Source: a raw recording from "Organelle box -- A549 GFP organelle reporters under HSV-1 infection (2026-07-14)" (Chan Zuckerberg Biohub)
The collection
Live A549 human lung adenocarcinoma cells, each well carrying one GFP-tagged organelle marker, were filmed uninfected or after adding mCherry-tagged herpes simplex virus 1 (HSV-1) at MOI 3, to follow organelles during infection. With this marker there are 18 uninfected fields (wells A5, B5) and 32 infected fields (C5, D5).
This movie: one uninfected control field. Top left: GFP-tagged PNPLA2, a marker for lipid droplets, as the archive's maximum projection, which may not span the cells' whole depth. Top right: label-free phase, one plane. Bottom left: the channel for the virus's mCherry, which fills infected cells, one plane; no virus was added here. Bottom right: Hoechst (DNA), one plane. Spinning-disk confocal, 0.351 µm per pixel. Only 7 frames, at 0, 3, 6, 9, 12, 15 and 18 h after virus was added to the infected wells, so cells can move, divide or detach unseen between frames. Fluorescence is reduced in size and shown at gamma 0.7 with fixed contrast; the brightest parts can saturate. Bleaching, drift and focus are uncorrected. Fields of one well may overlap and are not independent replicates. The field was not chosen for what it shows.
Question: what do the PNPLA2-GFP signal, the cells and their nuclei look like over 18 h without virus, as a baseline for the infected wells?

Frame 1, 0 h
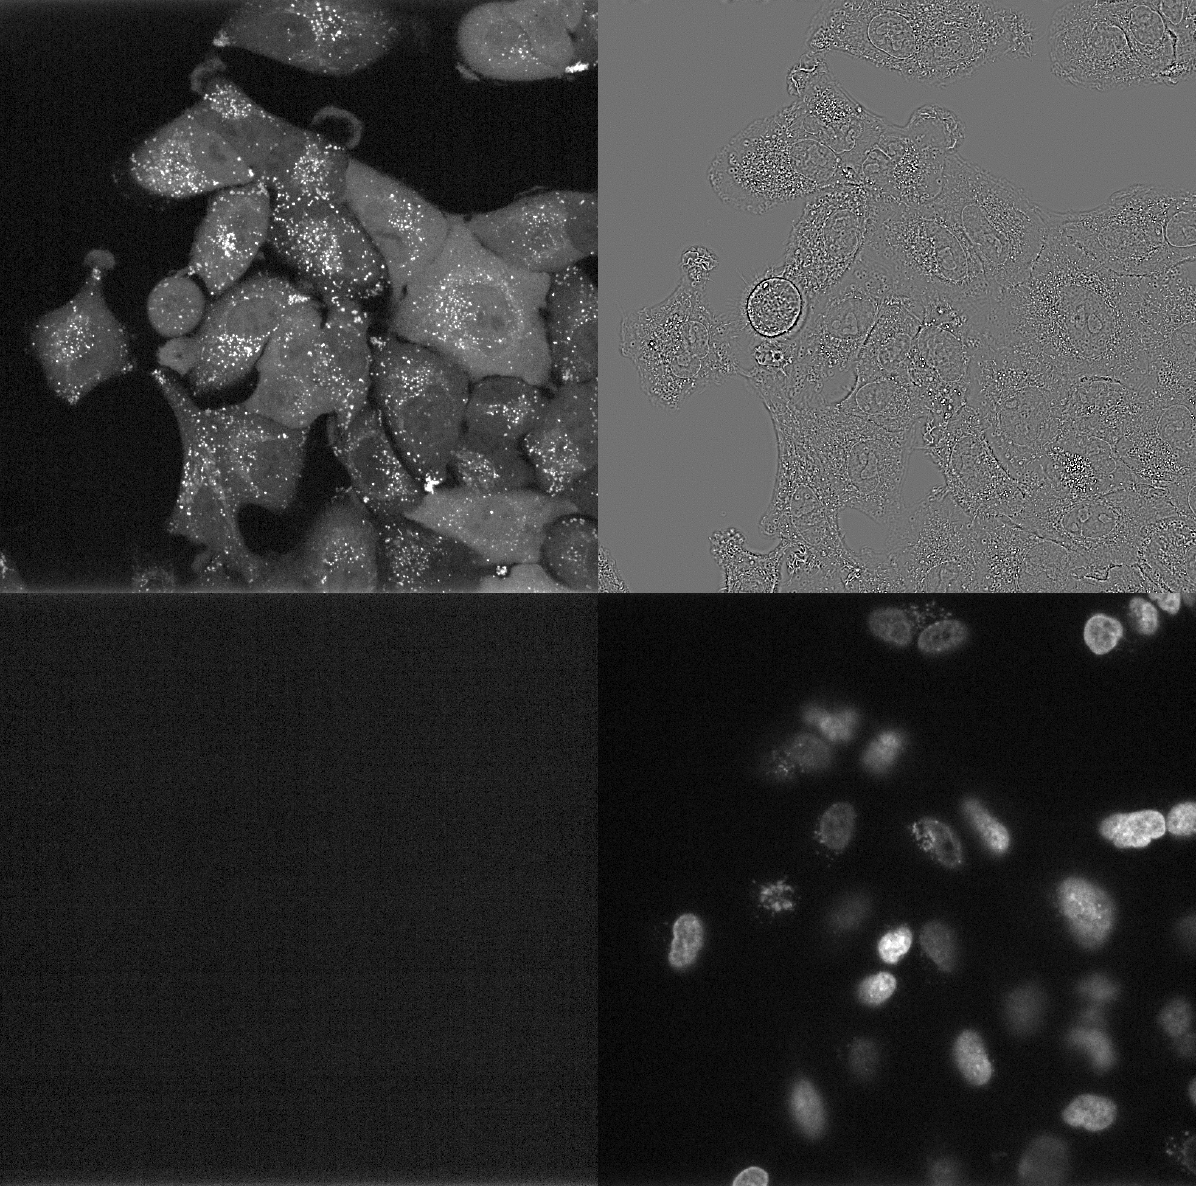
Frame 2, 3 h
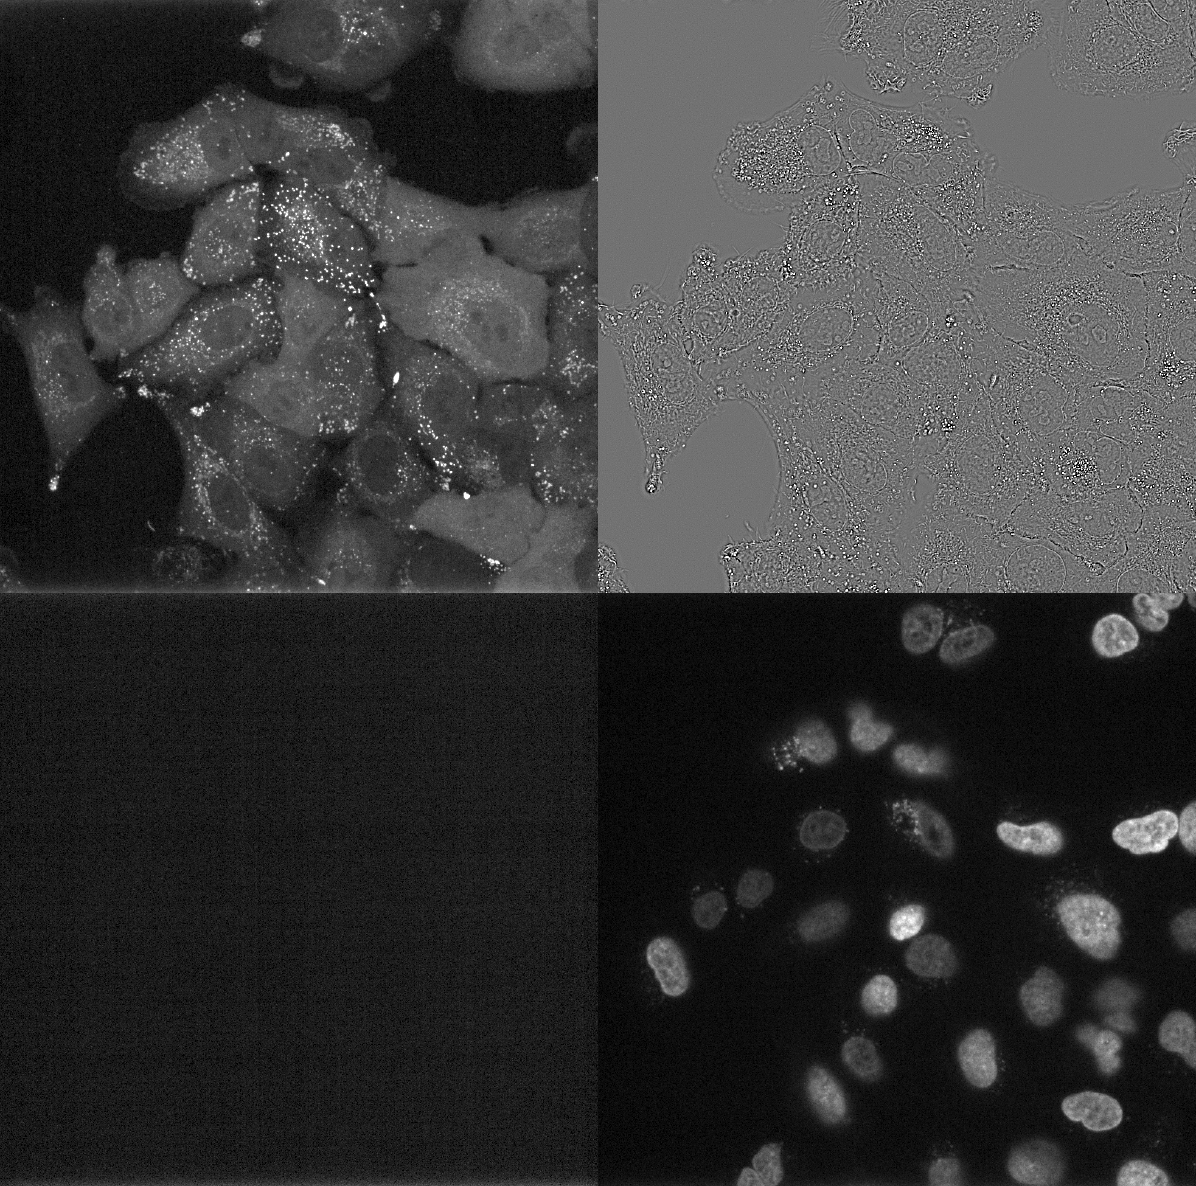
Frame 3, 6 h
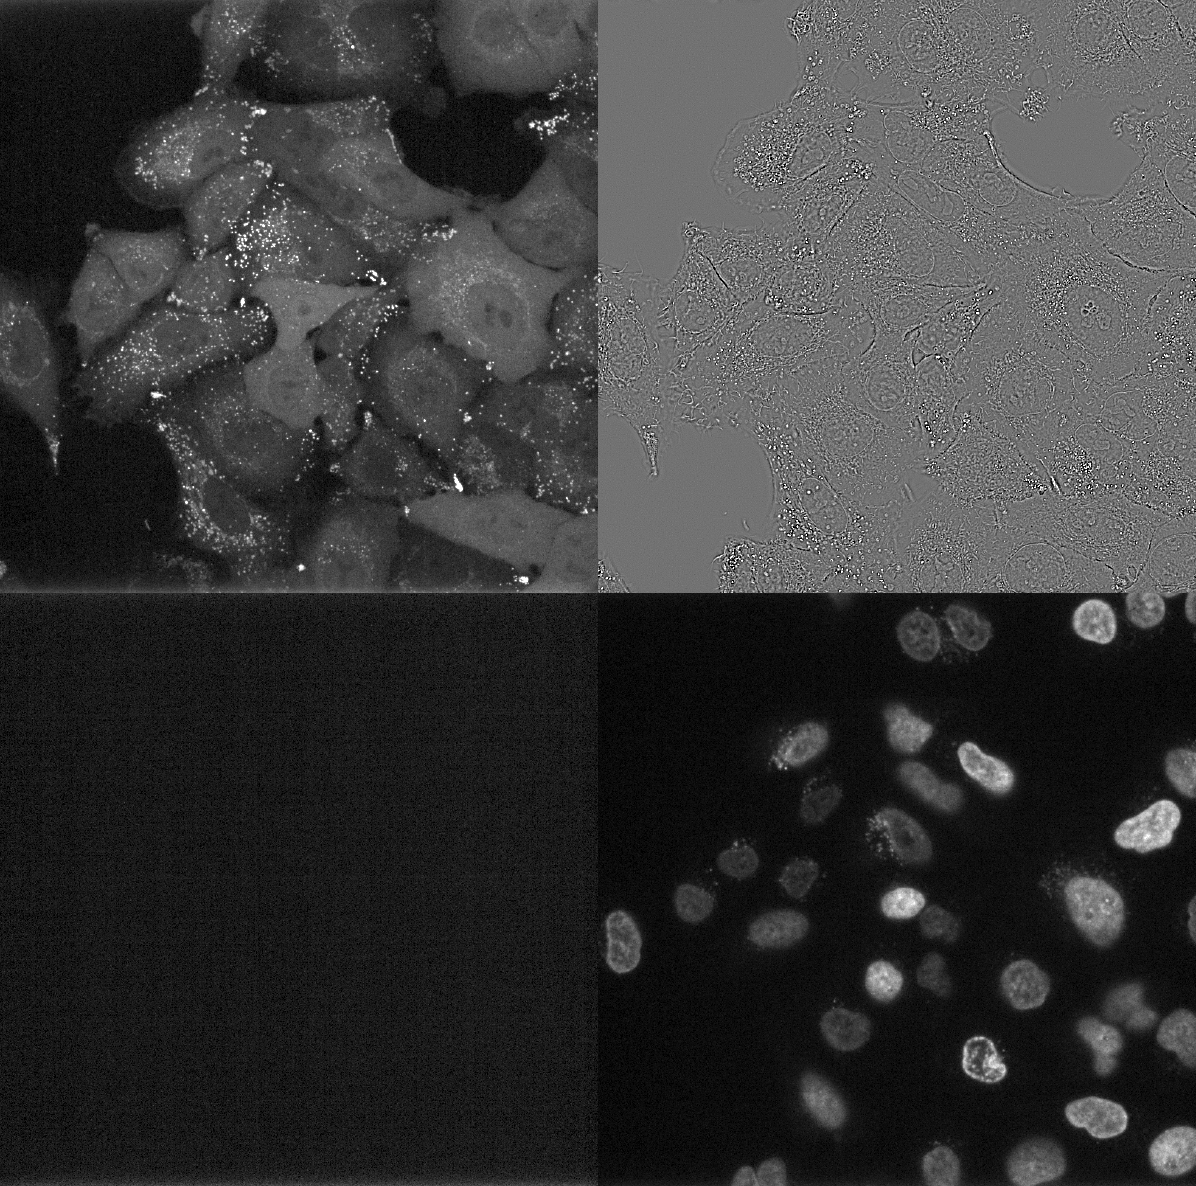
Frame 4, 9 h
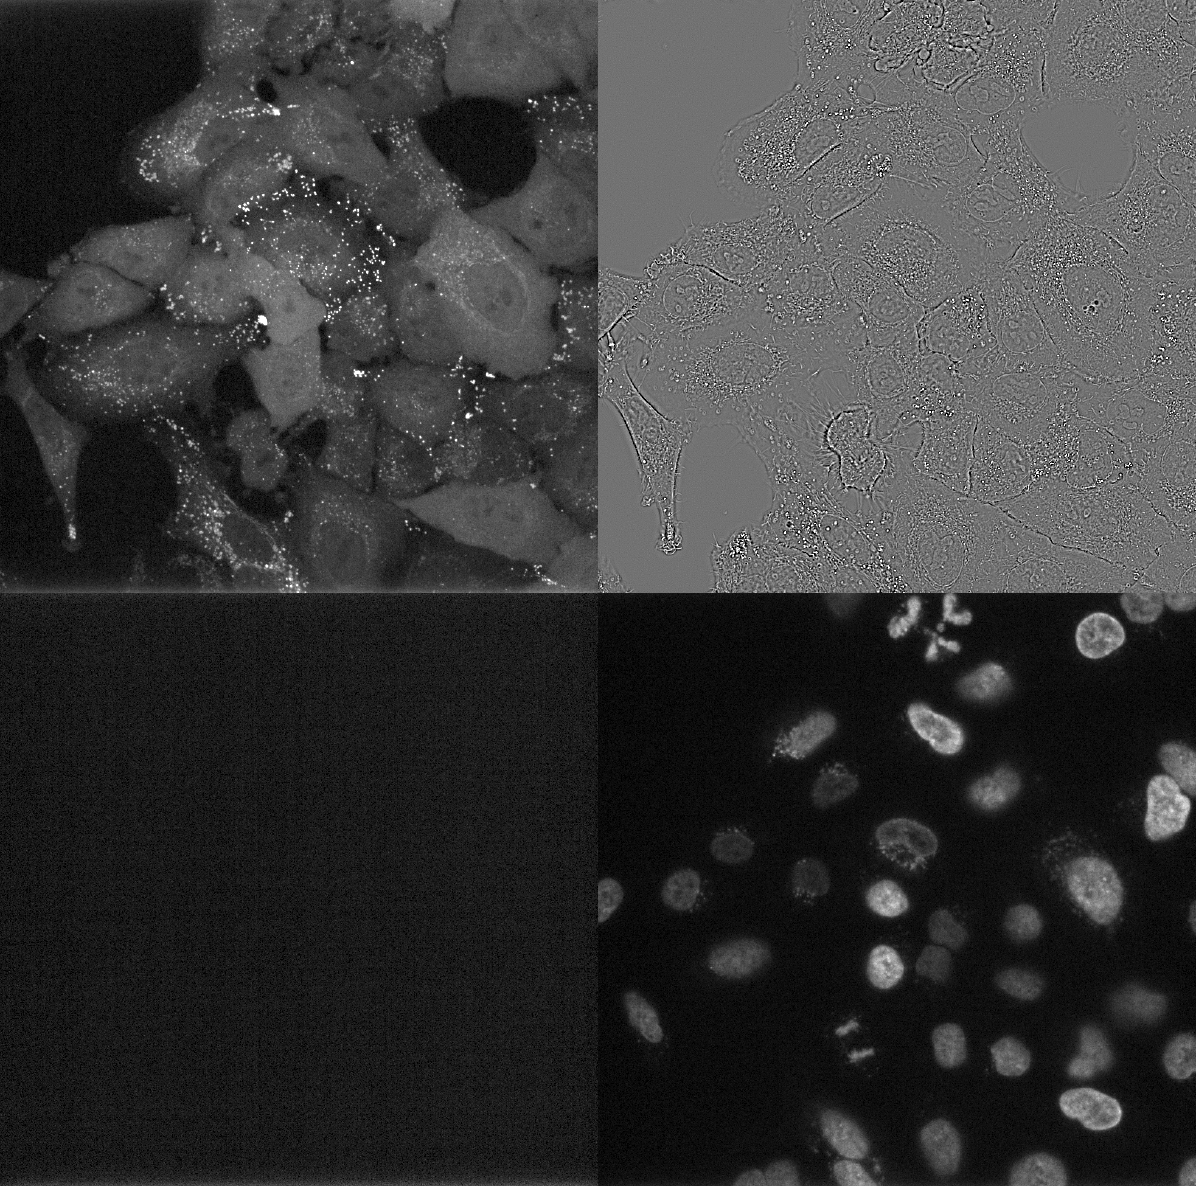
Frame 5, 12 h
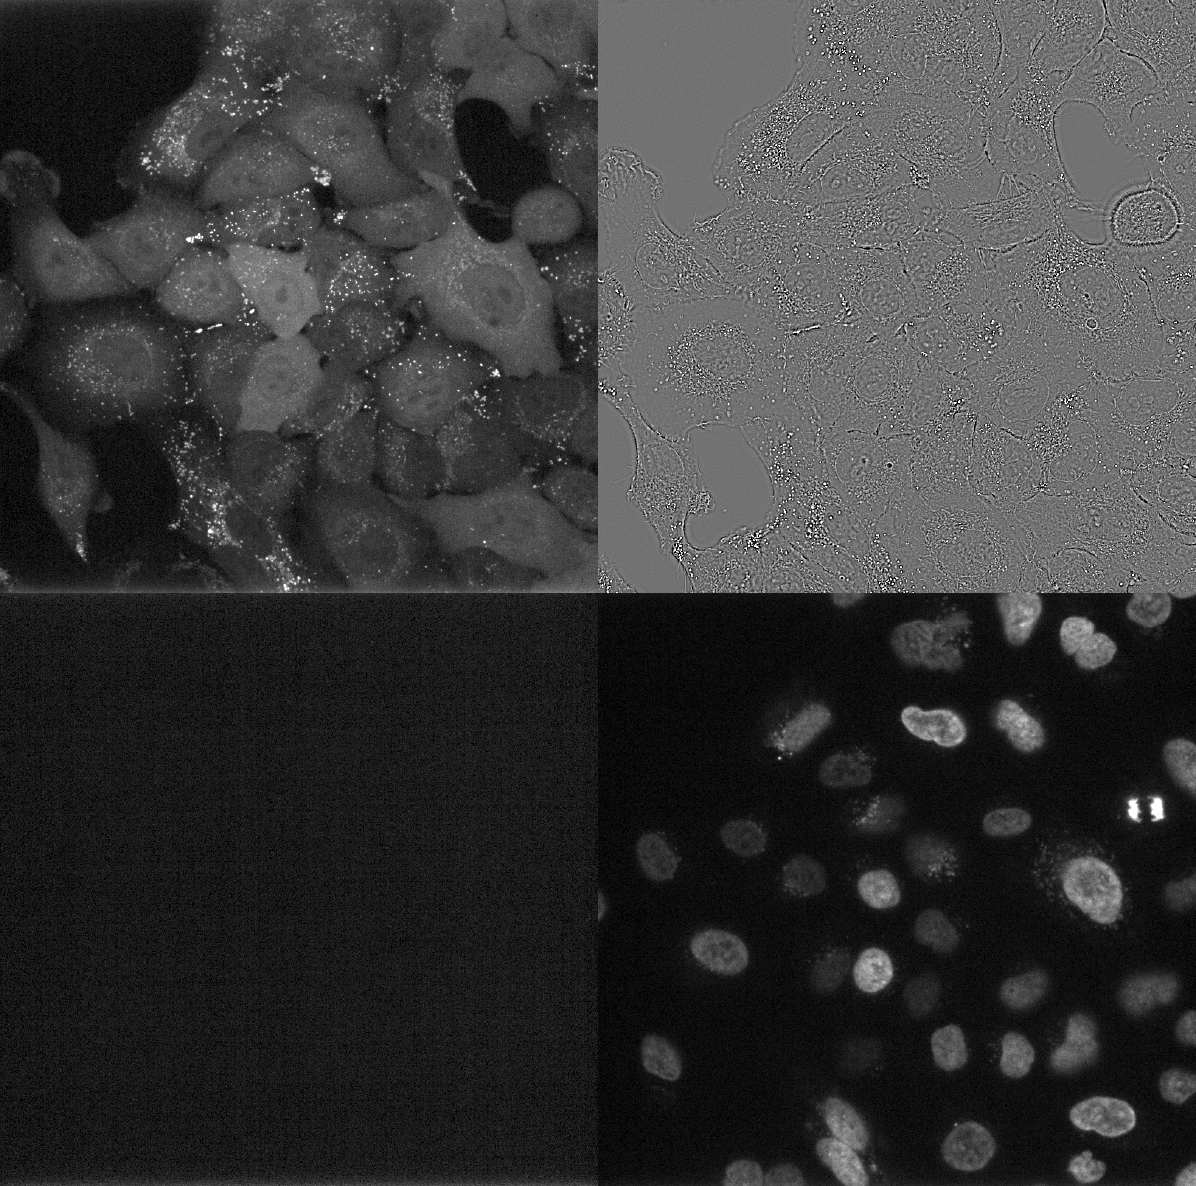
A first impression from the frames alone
A probably binucleate cell enters multipolar anaphase and survives at least 9 h as one cell with a creased, multilobed nucleus. Frames show two dim nuclei side by side at 0, 3 and 6 h, three chromatin groups with fragments between them at 9 h, and one large dim lobed nucleus in one spread cell from 12 to 18 h, its lobes drawing into a folded mass. Established: binucleate cells often carry extra centrosomes, which can give multipolar spindles. Inference: both nuclei entered one mitosis together, cytokinesis failed, and the separated chromatin was re-enclosed in one nucleus. It is a rare before, during and after sequence in an untreated cell, and warns that lobed giant nuclei in infected wells need not be viral.

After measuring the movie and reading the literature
Two-nucleus cell fails a three-way division
In an uninfected lung-cancer culture, one cell that appeared to have two nuclei sorted its chromosomes into three groups and began to pinch apart, but three hours later it looked like a single cell with one lobed nuclear mass, a known accident of cancer-cell division.

Limits first: this is 1 cell, cut by the frame's top edge, sampled every 3 h, with DNA in one plane and no spindle, centrosome or membrane marker. The order of states is seen; the mechanism is not tested.

Cells with two nuclei are a by-product of failed division, and when they divide again surplus centrosomes can pull chromosomes to more than two poles (established knowledge). At 0 and 3 h two dim touching nuclei sit in one spread cytoplasm beside empty dish, with no visible internal edge and one shared droplet patch. At 9 h the pair is gone and three bent chromatin groups lie around central fragments, with 41, 31 and 28% of the signal. This fits a tripolar anaphase or telophase. The first reader missed that phase shows a three-lobed cell whose clefts have GFP of 27-49 against 63-70 in the lobes. The cell had started to cleave, so furrows probably formed and regressed, or new daughters re-fused.

By 12 h there is one dim lobed mass, 515 µm² against 575 µm² for the pair at 6 h. Against six reference nuclei the retained Hoechst signal is 0.86-1.81, median 1.00; losing one group would leave 0.59-0.72. At 15-18 h the references disagree, ranging from 0.60 to 1.33, so loss of a daughter over the edge is unlikely but not excluded. GFP detects no border through the mass at 15-18 h; at 12 h that test cannot tell, and a maximum projection can hide borders.

A single re-formed nucleus is not established. From 15 h bright lines split the mass into three sectors, with a phase line along one. Three nuclei pressed together would look similar, as in a trinucleate cell of another uninfected field.

The sequence recurred in 0 of 5 other movies. Four multinucleate-looking cells in three uninfected fields could be matched at 0 and 18 h, and 0 of 4 divided. The modest lesson is that multiple or lobed nuclei exist here without virus, so infected wells need a time-zero comparison.

There is no source paper. The chain is known: multinucleated lung cancer and RPE-1 cells under chrysotile divide into two to four daughters that often fuse (PMC4891019); untreated MCF10A make tripolar mitoses with surviving polyploid progeny (PMC13325660); genome-doubled HCT116 daughters fuse after multipolar segregation (PMC13267767). What is left is one example in untreated A549.

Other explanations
1. One daughter left through the top edge, or only two of three re-fused: about 14%. The 12 h retention argues against it (6 of 6 references), but some 15-18 h references allow it, and Hoechst is one plane.
2. Two or three tightly overlapping daughter cells remained after 12 h, with the border hidden by the GFP maximum projection; the phase line at 15-18 h could be that border: about 5%. The absence of a GFP dip at 15-18 h argues against it.
3. Two touching mononucleate cells at 0-6 h: about 2%. The shared cytoplasm with no visible border argues against it.
4. The lobed mass is another cell that moved in: about 1%. Matching dimness, puncta and position argue against it.
Variants that leave the main account standing: a fourth chromatin group outside the plane or frame (about 10%); three abutting nuclei instead of one creased nucleus (about 50%), because a trinucleate cell in A_5_0 shows similar lines.
Light or Hoechst stress as the cause cannot be tested here.

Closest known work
Nearest: PMC4891019 (passages read): chrysotile-treated LC-HK2 lung cancer and RPE-1 cells. Multinucleated cells mostly enter multipolar mitosis, divide into 2-4 daughters, and these often fuse into bi- or multinucleated cells. Same sequence; differs in cell line and in being fibre-induced.
PMC13325660 (passages read): spontaneous tripolar mitosis in untreated MCF10A, about 1-2%, 99.4% survival, polyploid progeny attributed to cytokinesis failure, said to be confirmed by live imaging (its Fig. S8, not seen). Same outcome, untreated; a binucleate start was not traced in what I read.
PMC5355243 (passages read): asbestos-treated HBEC and MeT5A; binucleated cells also arise from mitoses of binucleated cells and from incomplete multipolar mitoses.
PMC13267767 (passages read): HCT116 after induced genome doubling; daughters of tri- and tetrapolar segregation often fuse into multinuclear cells.
PMC6721694 (passages read): heat-stressed MGC-803 and MCF-7; polyploid cells from cytokinesis failure or fusion have more multipolar than bipolar divisions.
PMC6039982 (passages read): A549 time-lapse with yessotoxin, multipolar and asymmetric divisions.
PMC6199859 (passages read): staurosporine produces polynucleated A549 giants; a significant fraction is reported in treated but not untreated cultures.
PMC9957731 (passages read): multipolar and restitution multipolar endomitosis giving pleomorphic nuclei in ovarian cancer cells.
Left as new: only one example in untreated A549.

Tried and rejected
Saturation: no pixel at or above 250 in the object. Thresholds: one object at 30, three groups at 45-75 with one extra small fragment from 60. The 9 h Hoechst sum (2.05 M) was not used for retention because condensed chromatin fills the plane differently. My first retention estimate rested on two hand-picked neighbours (95-104% at 12 h) and left out a third, at (490, 308), that gives about 87% by hand; it is replaced by the automatic chains of a check. Those are few and scattered: 6 references at 12 h, two of which fell to about half (0.49, 0.51) and raise the upper range; at threshold 20 only one reference survives, giving 1.05 at 12 h but 0.64 and 0.59 at 15 and 18 h, which goes against full retention. The GFP border test was run on real borders too and fails to discriminate at 12 h (0.84). A bright beaded object in A_5_0 at 9-18 h was not counted as mitosis. An irregular mitosis in D_5_14 ended in two nuclei and was not counted. A pair at the bottom of B_5_0 could not be followed securely and was left out of the multinucleate count.
Could processing have made it? The GFP maximum projection can hide a border or fill a cleft, so it could fake a single cell at 12-18 h, but it would weaken the 9 h clefts, not create them; phase (one plane) shows them independently. Single-plane Hoechst could miss a fourth group or a lost nucleus. No averaging is involved. Reduction in size, gamma and fixed contrast do not create three groups. The 3 h sampling is the main risk for identity and for the regression claim.

